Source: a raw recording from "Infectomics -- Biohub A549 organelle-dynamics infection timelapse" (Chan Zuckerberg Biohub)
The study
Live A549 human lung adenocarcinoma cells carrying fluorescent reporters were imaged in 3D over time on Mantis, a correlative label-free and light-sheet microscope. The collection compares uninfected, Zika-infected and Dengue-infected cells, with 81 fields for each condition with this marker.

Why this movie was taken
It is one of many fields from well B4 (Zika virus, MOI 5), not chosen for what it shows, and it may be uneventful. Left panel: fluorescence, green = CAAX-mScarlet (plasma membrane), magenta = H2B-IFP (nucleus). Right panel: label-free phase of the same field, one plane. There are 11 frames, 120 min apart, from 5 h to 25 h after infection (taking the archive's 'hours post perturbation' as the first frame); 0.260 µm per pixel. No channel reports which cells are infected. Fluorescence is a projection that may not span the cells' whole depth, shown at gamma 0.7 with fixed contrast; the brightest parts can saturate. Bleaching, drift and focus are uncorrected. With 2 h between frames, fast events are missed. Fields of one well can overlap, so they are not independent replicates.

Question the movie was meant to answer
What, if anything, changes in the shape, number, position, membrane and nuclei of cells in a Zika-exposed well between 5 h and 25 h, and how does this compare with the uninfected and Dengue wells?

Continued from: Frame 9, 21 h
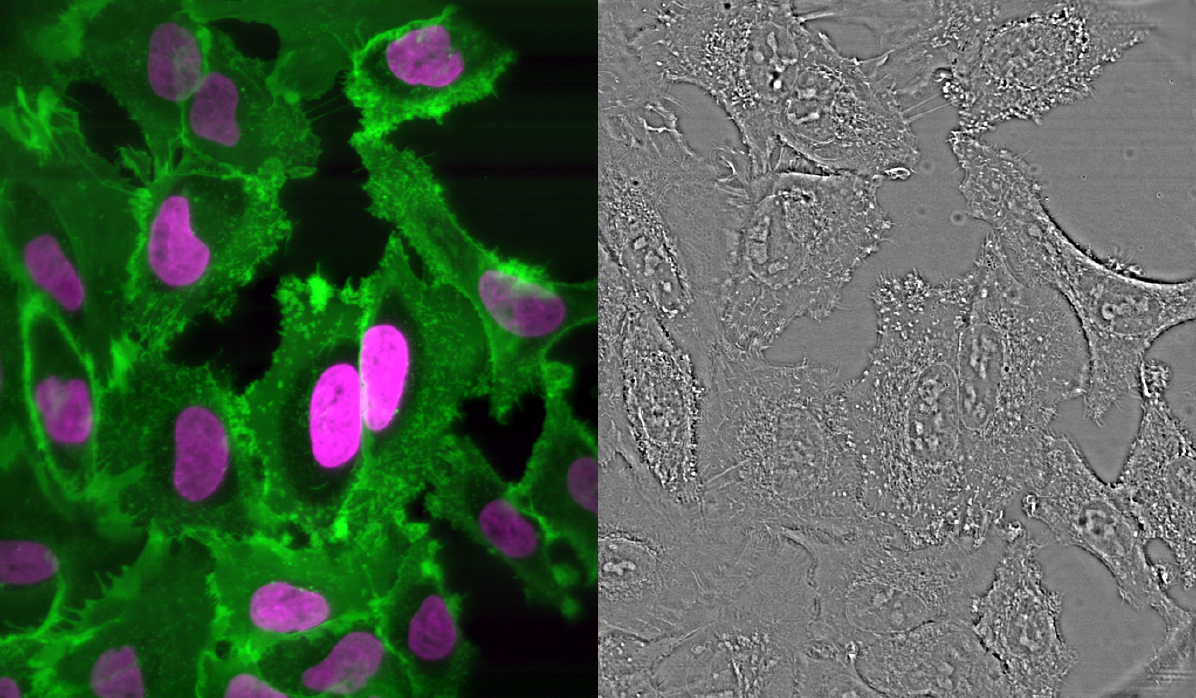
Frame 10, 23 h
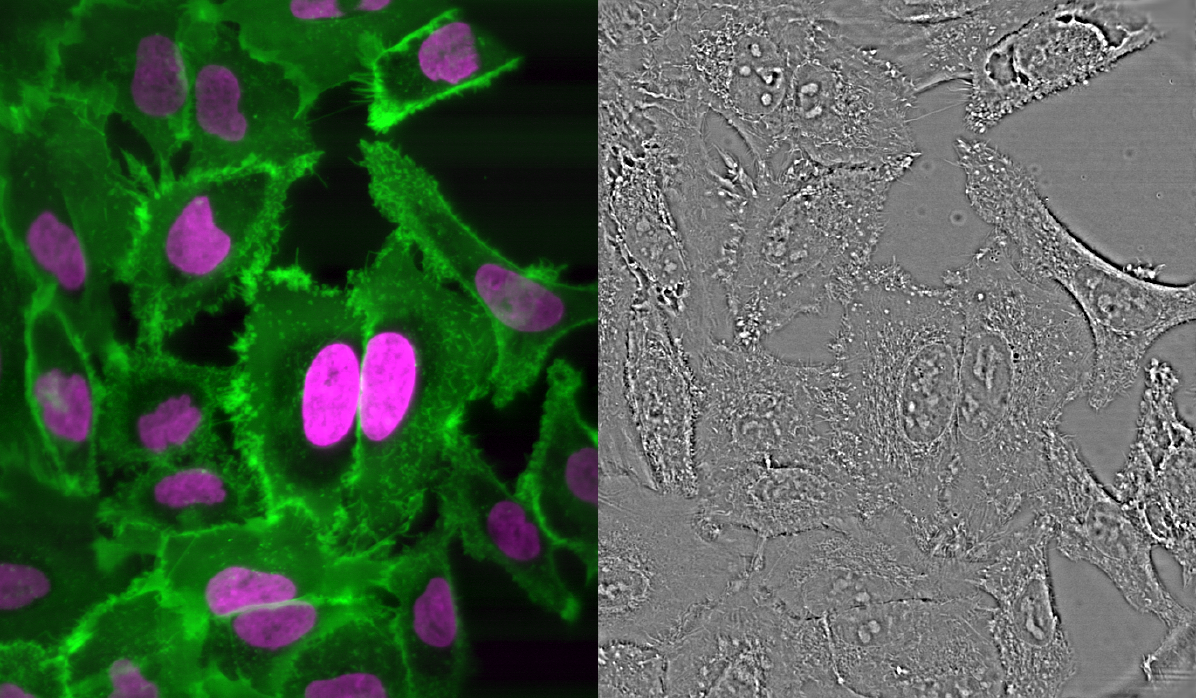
A second clear division fell within this gap. The cell left of the central pair had one large oval nucleus at 21 h; two smaller nuclei with crumpled outlines now lie in its place, sharing its H2B almost equally, with decondensed chromatin as in early G1. The daughters have already flattened back among their neighbours, so spindle, furrow and respreading again fit within 2 h. The cell's infection status is unknown.

The traceable earlier daughter now presses its nucleus against another across a straight CAAX-mScarlet border. Its partner could be the sister, but that nucleus has about a third less H2B signal, whereas the sisters nearly matched at 19 h, so a neighbour is as likely. The central pair's nuclei have slid level again.

The uppermost cell has drawn into a narrow, taut shape and broken its contact with the migrating cell, suggesting contraction outpaced adhesion. Smooth, dark-rimmed spaces now flank its nucleus in phase, inside the CAAX-mScarlet outline, so they are not gaps between cells. Zika causes cytoplasmic vacuolation in human myoblasts (PMC7508361), but folds or steep edges in this single plane could look similar, and its nucleus is not fragmented. The upper-left nucleus is now sharply notched with its mean H2B signal unchanged, so the notch reflects shape alone.

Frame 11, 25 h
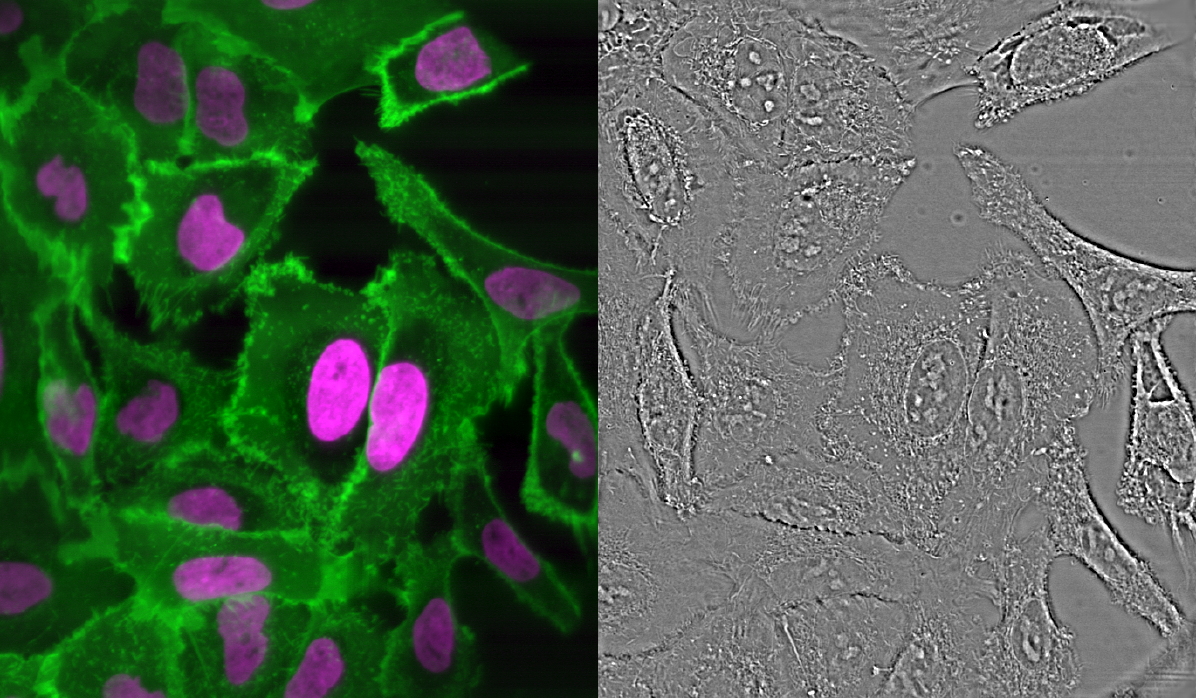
Early G1 daughters are separating and respreading. The newest pair, left of the central cells, have moved their nuclei apart, and CAAX-mScarlet membrane now arcs between them. Their nuclei look less crumpled, which supports normal post-mitotic recovery. The two nuclei pressed together below them at 23 h have also shifted: the upper, the traceable older daughter, has smoothed into a rod, while the dimmer lower one has turned roughly end-on to the border, where overlapping membrane folds drape its tip.

The central nuclei have slid out of register again and the right one shows a slight notch on its border side, favouring intermittent border pressure.

The uppermost cell's dark-rimmed spaces have shrunk, but similar ones now flank the nucleus of the right-edge cell, again inside its membrane outline. That cell has drawn into a narrow, taut shape, its nucleus has become bean-shaped, and a bright CAAX-mScarlet focus sits in the hollow, probably a gathered centrosome-Golgi or recycling compartment. A far-left nucleus has become lobed and smaller in outline. Contraction and steep folds could explain these changes; vacuolation and a one-sided viral compartment, as described in Zika-infected A549 cells (PMC13288479), remain possible.

By 25 h this field shows motility, division and no clear death. Any Zika effect would need comparison across the wells.

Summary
A549 cells move by pushing out actin-driven protrusions, adhering, contracting and releasing their rear, while CAAX-mScarlet reports the resulting edges and H2B-IFP the nuclear cycle. From 5 to 11 h the cells crawled over open substrate and repeatedly made and broke contacts, leaving retraction fibres and tethers; one travelled about 45 µm between 9 and 11 h. From 11 to 13 h two cells separated, each moving about 26 µm, and the one that met the central pair had by 15 h a taut edge and a nucleus that had recovered from indentation. One division was probable by 7 h, and another was possible by 15 h. A cell in apparent prophase at 17 h had become two by 19 h, and a second clear division occurred between 21 and 23 h. Traceable daughters respread and their nuclei became smoother, although some stayed irregular. The central cells remained joined for 20 h while their nuclei slid along the shared border. By 25 h cells covered nearly nine-tenths of the field, up from about seven-tenths, and a few had become narrow and taut. No clear death was seen, but one small cell's fate was unresolved.

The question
Partly answered. Shape, position and contacts change throughout. Visible nuclei rise from roughly 16 at 5 h to about 21 at 25 h, through division plus movement across the field edges. The membranes show ruffles, retraction and reshaped borders, but no sustained blebbing. Nuclei indent, and many recover; several are irregular at 21–25 h, some of them after mitosis. The clearest evidence is at 5, 11, 15, 17–19, 21–23 and 25 h.

A small comparison with three uninfected fields, one more Zika field and one Dengue field narrows what could be viral. Uninfected cells also crawl, ruffle, divide, fill space and carry notched nuclei, so those features are not specific. Smooth spaces hugging the nucleus inside the cell outline recur in the other Zika field, and one Dengue cell has spongy, vacuole-filled cytoplasm at 23 h; in the uninfected fields the clearest dark-rimmed spaces were gaps between cells. Several cells in the other Zika field rounded, blebbed and fragmented their chromatin by 21–25 h, and a Dengue cell blebbed with condensed chromatin at 15 h; this field shows neither. Some uninfected cells had small or clumped nuclei of uncertain meaning. With so few fields, different densities and infection unmarked, this is a lead, not an effect of Zika established here. The lack of death in this field does not exclude infection.

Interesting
1. Nuclear indentations come and go: the right central notch disappears by 17 h and returns slightly by 25 h, while the upper-left and right-edge nuclei become bean-shaped late, the latter around a bright CAAX-mScarlet focus. Because uninfected cells also have notched nuclei, cell forces and a deformable envelope are the simpler explanation (moderate confidence). Zika replication vesicles do cluster on one side of the nucleus in A549 cells (PMC13288479), so a viral compartment remains an alternative. Test by imaging lamin A/C, a centrosome-Golgi marker and viral dsRNA or NS3, with and without myosin inhibition.

2. Smooth, dark-rimmed spaces flank the nuclei of narrow, taut cells at 23–25 h, inside the membrane outline. Their recurrence in another Zika field favours a virus-associated change, but they may be steep folds of contracted cells (low confidence in either). Test with full phase z-stacks, an ER marker and envelope-protein staining, scored blind in all three conditions.

3. The central cells have the strongest H2B signal and neither divides in 20 h. They may be sisters sharing inherited expression, with a long or arrested cycle (low confidence; saturation limits comparison). An uninfected field holds a similarly bright, paired set of nuclei, so the brightness itself need not reflect infection. Test with longer lineage tracking, a FUCCI reporter and DNA-content measurement.

